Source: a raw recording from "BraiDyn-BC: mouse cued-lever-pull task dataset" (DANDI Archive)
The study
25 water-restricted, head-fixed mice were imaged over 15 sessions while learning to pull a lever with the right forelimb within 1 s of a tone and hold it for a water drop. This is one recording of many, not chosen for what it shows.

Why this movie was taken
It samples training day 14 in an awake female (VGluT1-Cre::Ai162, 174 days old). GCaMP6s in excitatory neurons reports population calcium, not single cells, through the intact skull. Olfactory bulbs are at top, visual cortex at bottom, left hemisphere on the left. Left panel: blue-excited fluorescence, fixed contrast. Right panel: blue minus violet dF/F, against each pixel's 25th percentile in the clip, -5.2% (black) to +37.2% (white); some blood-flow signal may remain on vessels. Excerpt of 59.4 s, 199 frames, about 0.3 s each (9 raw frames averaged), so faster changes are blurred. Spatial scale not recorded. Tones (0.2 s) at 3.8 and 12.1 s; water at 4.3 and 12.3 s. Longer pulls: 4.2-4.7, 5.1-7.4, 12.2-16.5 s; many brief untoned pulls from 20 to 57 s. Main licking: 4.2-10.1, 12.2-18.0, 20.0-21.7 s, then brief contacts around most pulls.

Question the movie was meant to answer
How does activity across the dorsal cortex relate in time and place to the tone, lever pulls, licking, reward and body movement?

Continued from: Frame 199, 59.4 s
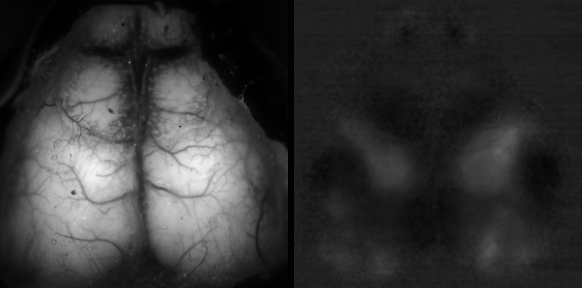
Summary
Excitatory neurons in dorsal cortex, linked by thalamic, corticocortical and callosal connections, activate as shifting, largely bilateral networks. GCaMP6s pools their calcium and decays slowly, so each fall lags the drop in firing. Frontal and lateral somatosensory areas were active at 0 s, with a brief untoned pull and lick, then faded by 0.9 s as medial sensorimotor cortex rose. Both trials engaged frontal and sensorimotor cortex (4.8 and 12.3-12.9 s), then narrowed to paired limb or trunk territories, which sagged during the second lever hold (15.9 s) and rebounded at release (16.5 s). Visual cortex burst at 11.1 s, between licking and the second tone, with little body movement.

After 20 s, similar states recurred without tone or water, mostly around untoned pulls. At 27.9, 36.3 and 48.3 s (pulls at 28.1, 36.6 and 48.2 s) frontal and lateral areas led and limb territories followed, usually within 0.3-0.6 s, probably movement followed by sensory feedback. At 39.9 s the limb delay was absent or brief. At 55.2-55.8 s frontal and lateral cortex activated with no pull, lick or marked body movement, and limb cortex was not recruited. Visual activity often returned as sensorimotor areas quietened (32.1, 43.5, 52.5-54.9 s), although the two could overlap.

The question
The movie answers this partly. Averaged over eleven untoned pulls, frontal and lateral cortex rise in the 0.3 s step holding pull onset and peak in the next; limb or trunk cortex, low before the pull, peaks about 0.3 s later and stays raised for over a second. At 36.3 and 44.7 s cortex was active before the lever moved. Limb calcium follows the load sensor's body-movement reading (r about 0.6-0.75 across 2 s bins), whereas lateral and visual calcium hardly do, so posture and whole-body movement probably drive the limb state. Its bilateral form, often stronger on the right (59.4 s), also argues against right-forelimb control alone. Tone, pull, water and licking overlap in both trials. Retrosplenial cortex rose between the first tone and pull (3.9 s) but had begun before the tone, so no cue or reward response can be isolated. Visual cortex joined only the first trial. Two trials, 2 s load readings and 0.3 s averaging prevent firm timing or causal claims.

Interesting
1. Limb or trunk cortex usually activates after frontal and lateral cortex (28.5, 36.9, 49 s), but not at 55.8 s, when no pull was made. This could be sensory feedback, postural recruitment or corticocortical spread. I am fairly sure of the order, which recurs around pulls in two other sessions of this mouse, unsure of the cause. Align full-rate imaging to limb and whisker video, then silence frontal cortex or block limb afferents.

2. Visual cortex activates strongly without a listed stimulus (11.1, 32.1, 52.5 s), sometimes more on the right, and during both low and high body movement. Eye movement, arousal, spontaneous activity or stray light could drive it. The events are clear, their origin is not. Track pupil, eyes and whiskers, repeat in darkness, and compare both hemispheres across sessions.

3. The olfactory bulbs dip slightly at pull onset and brighten about 1.2-1.5 s later, as frontal activity wanes (29.1, 42.6, 58.8 s); they also stay bright during licking (13-17, 21-23 s). Sniffing could drive mitral and tufted cells; cortical feedback, movement or blood flow could contribute. I am moderately sure of the recurrence, less of its source. Record respiration, block the nostrils and image a calcium-insensitive control.

